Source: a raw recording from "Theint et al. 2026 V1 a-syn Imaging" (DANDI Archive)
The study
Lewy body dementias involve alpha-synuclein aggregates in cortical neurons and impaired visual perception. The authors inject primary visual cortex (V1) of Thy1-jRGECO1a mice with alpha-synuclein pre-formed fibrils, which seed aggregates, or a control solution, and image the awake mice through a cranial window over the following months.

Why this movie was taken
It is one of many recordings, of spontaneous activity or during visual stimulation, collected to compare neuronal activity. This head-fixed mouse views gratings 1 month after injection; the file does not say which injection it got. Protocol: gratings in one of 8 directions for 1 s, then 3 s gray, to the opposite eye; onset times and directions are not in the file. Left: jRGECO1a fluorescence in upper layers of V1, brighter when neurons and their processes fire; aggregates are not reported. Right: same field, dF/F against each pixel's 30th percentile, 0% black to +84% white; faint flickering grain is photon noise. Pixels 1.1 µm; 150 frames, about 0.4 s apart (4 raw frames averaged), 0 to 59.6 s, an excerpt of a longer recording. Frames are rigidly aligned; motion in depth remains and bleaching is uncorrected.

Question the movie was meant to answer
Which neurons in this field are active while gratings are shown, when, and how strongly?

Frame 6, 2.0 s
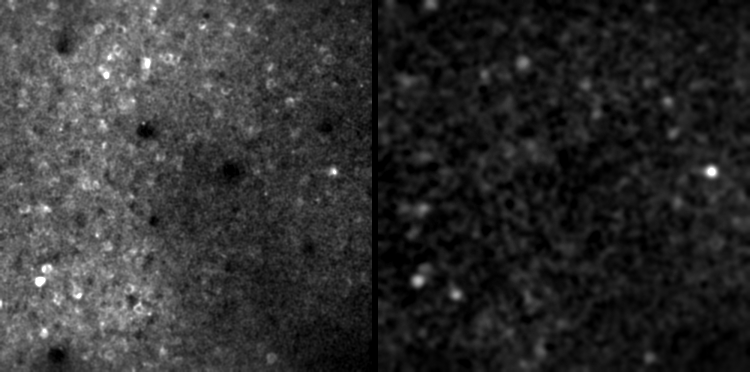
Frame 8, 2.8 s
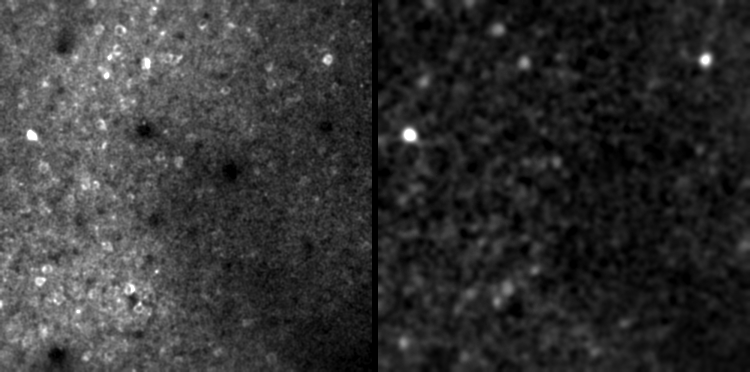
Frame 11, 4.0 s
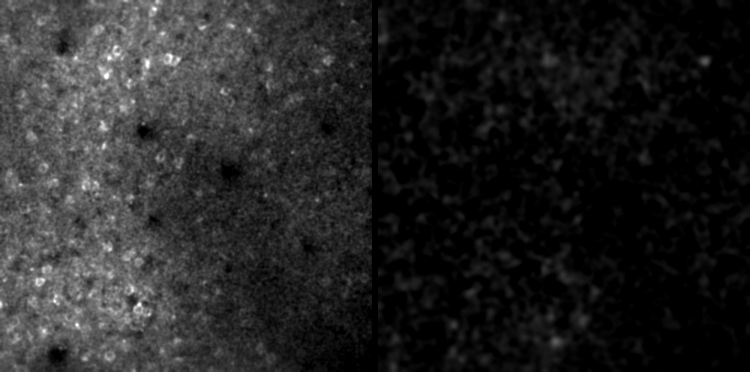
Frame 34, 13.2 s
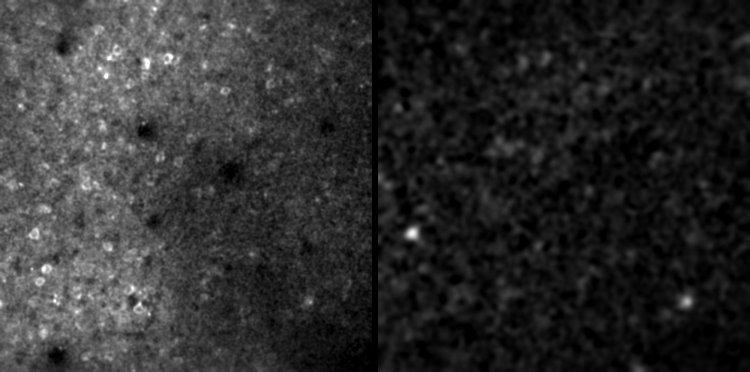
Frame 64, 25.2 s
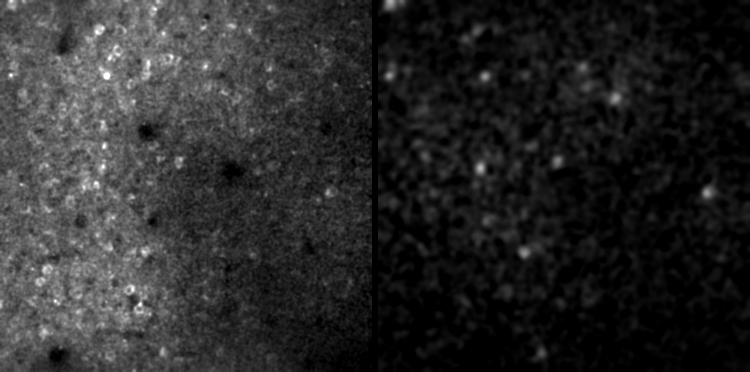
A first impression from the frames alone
Neuropil activity has a spatial gradient that reverses between the start and end of one burst. Seen: at 16.8 s, before the main burst, the right and lower right carry faint raised dF/F while the left and upper left are dark. At 18.4 s, as it ebbs, the left stays raised and the right is dark. Other partial frames (28.8, 37.2, 49.2 s) also look uneven. The notes treat the neuropil as one field-wide signal. Photon noise makes the dim right grainier in every frame, so it does not explain a reversal. Inference: activity could sweep across the retinotopic map as a travelling wave, or different regions could respond to onset and offset; a small brain tilt or local blood-volume change could mimic this.

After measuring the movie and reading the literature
Neighbouring patches of visual cortex differ in timing
In one burst the background glow in a mouse's visual cortex rose first at lower right and lingered at upper left; this sequence is real, and weaker local differences tied to the grating cycle appear in all 3 grating movies and none of 3 black-screen movies, but most bursts show no travelling wave.

The first reader saw correctly. With cell bodies, vessels and active spots masked, the background glow of nerve-cell processes at 16.8 s was 8-14% up along the right edge and roughly flat at left; at 18.4 s it was 6-9% up at upper and middle left and near baseline at lower right. Interleaved pixel halves agree at 0.99. Rise times fit a plane (R2 0.90, span 0.36 s), but frames 0.4 s apart cannot separate a moving front from two patches active in turn.

Tests that could not be run come first: grating onsets and directions are not in the file, depth motion and vessel diameter were not measured, and the source paper could not be opened. Cause is therefore untested.

Evidence against a simple reading: the cell order is not significant over 25 cells (p = 0.23), and removing a uniform-added-light pattern more than halves the event's gradient, to +3.4% then -3.5%. That correction also removes genuine signal on the dim right side. Light leak alone would have raised the left side and the vessels equally in absolute terms, which was not seen. Silent structures did not change during the event.

A travelling wave is not a general feature. Most activity is shared (87% of variance), directions vary, and wave-like bursts number 1 of 25 here and 9 of 105 over six movies, against 1.0 and 5.4 by chance. Reversals are no more frequent than in time-shuffled surrogates in any movie, although this one was the largest of 19, chosen because it looked extreme.

The reader's second idea, that regions respond at different times in the stimulus cycle, has some support. Local patterns left after removing the shared signal follow the 4 s cycle in 3 of 3 grating movies (3 mice) and 0 of 3 black-screen movies (2 mice), and this survives light removal. The effect is small: 9-15% of local variance, where shuffling gives about 5%. It is weak in one movie, and in the main movie the average right-side lead is partly explicable by added light. Taking out the cycle average leaves this burst almost intact (+7.5 to -7.1%), so the burst itself is mostly ongoing local activity.

Best reading: a shared V1 signal with small stimulus-locked and larger unlocked local differences, and one striking instance. Neuropil patches in mouse V1 are already known to share most activity and, as groups, to carry grating direction (PMC5519560); published visual waves are about a hundred times faster or more (PMC9376099). Injection status is unknown, so nothing here bears on alpha-synuclein.

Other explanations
1. Repeated travelling wave of fixed direction (about 5%). FOR: R2 0.90 in this event; cycle-phase lags exclude zero in 2 of 3 grating movies (rec_16236068: x -0.09 s, y -0.36 s; rec_16235913: x -0.38 s) but not in main (x -0.10 s, CI -0.237 to 0.003); slope follows burst rise in 4 of 6 movies (r 0.21-0.33). AGAINST: directions vary (Rayleigh p = 0.10 in main); wave-like bursts in main 1 of 25 against 1.0 expected.
2. Grating drift moving over the retinotopic map (within the best explanation; untestable without directions). Lags of 0.36 s or more also occur in 4 of 39 same-mouse black-screen bursts, so gratings are not needed.
3. Screen light entering the detector, cycle-locked and strongest in relative terms on the dim side (about 8% for the event, higher for main's average right-side lead). AGAINST: left unchanged at frame 43 while right rose; vessels take 0.61-0.70 of the absolute change, not 1; lock survives uniform-light removal. FOR: main's lead shrinks strongly under that removal.
4. Tilt or focus change (about 7%). AGAINST: shifts 0.2 px or less at frames 41-50; slope predicted at cross-validated R2 0.18 (x), -0.24 (y); silent-structure correlation 0.82-0.83 at frames 43-47 against clip mean 0.827, SD 0.006. FOR: focus index on the right reaches 1.2 at frame 44, when cells also fire; on the right, bright cells scale 1.29, near multiplicative 1.24, although vessels scale 0.57 and not 0.78.
5. Blood volume (about 3%): too fast (0.4-0.8 s, inference); vessel diameter not measured.
6. Photon noise: excluded (0.99).
7. Processing: 4-frame averaging and a 10 Hz raster can add at most about 0.1 s, rigid alignment moved frames 2 raw px at most, a fixed per-pixel baseline cannot reverse over time; none gives 0.36 s. The 60 s excerpt limits cycles to 15.

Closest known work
Nearest: PMC5519560 (opened at passages), two-photon neuropil in awake and anaesthetized mouse V1 during gratings: shared fluctuations falling about 11% by 200 µm, and groups of patches decode grating direction. Same: shared signal plus local, stimulus-related differences. Left as new: only the single-burst sequence across 0.4 mm and the cycle-locked timing differences in jRGECO1a.
PMC9376099 (opened at passages): visually evoked travelling waves in awake mice, 0.11 and 0.8 m/s; electrical, about 100-fold faster or more.
PMC5401891 (opened at passages): propagating cortical slow waves, voltage imaging, sedated to awakening; cortex-wide.
PMC7366664 (opened at passages): fixed retinotopic asymmetry of motion responses in V1; strength, not timing.
PMC8643497 (opened at passages): alpha-synuclein cortex study; neuropil only as contamination in those passages.

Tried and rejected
Raised reversal rate: not found in 6 of 6 movies. Raised reversal SIZE: the largest reversal beats surrogates in main (p < 0.002) and rec_16236068 (p = 0.034), near in rec_16235913 (0.078), not in 3 of 3 black-screen movies (0.34-0.91); this favours a visual share. My earlier reading that the gradients are not specifically visual was dropped after checks: their size is similar without gratings, but cycle locking is not. Wave counts: above surrogates in 1 of 6 movies; the method recovers injected lags of 0.2, 0.35, 0.7 s as 0.18, 0.32, 0.69. Main's later-phase average (phases 6-7) shows no opposite gradient (-0.1 ± 0.6%), the sign change being at phases 4-5. Without the two strongest cycles the early x slope is 0.9 ± 0.4%. The scan axis was not found. Motion regression on the global signal (R2 0.71 in main) is uninformative, since the focus index rises with firing (inference). A check stopped on a function argument, rerun as 14. The locked fraction printed in a check is 15-fold too small; values here are from a check.

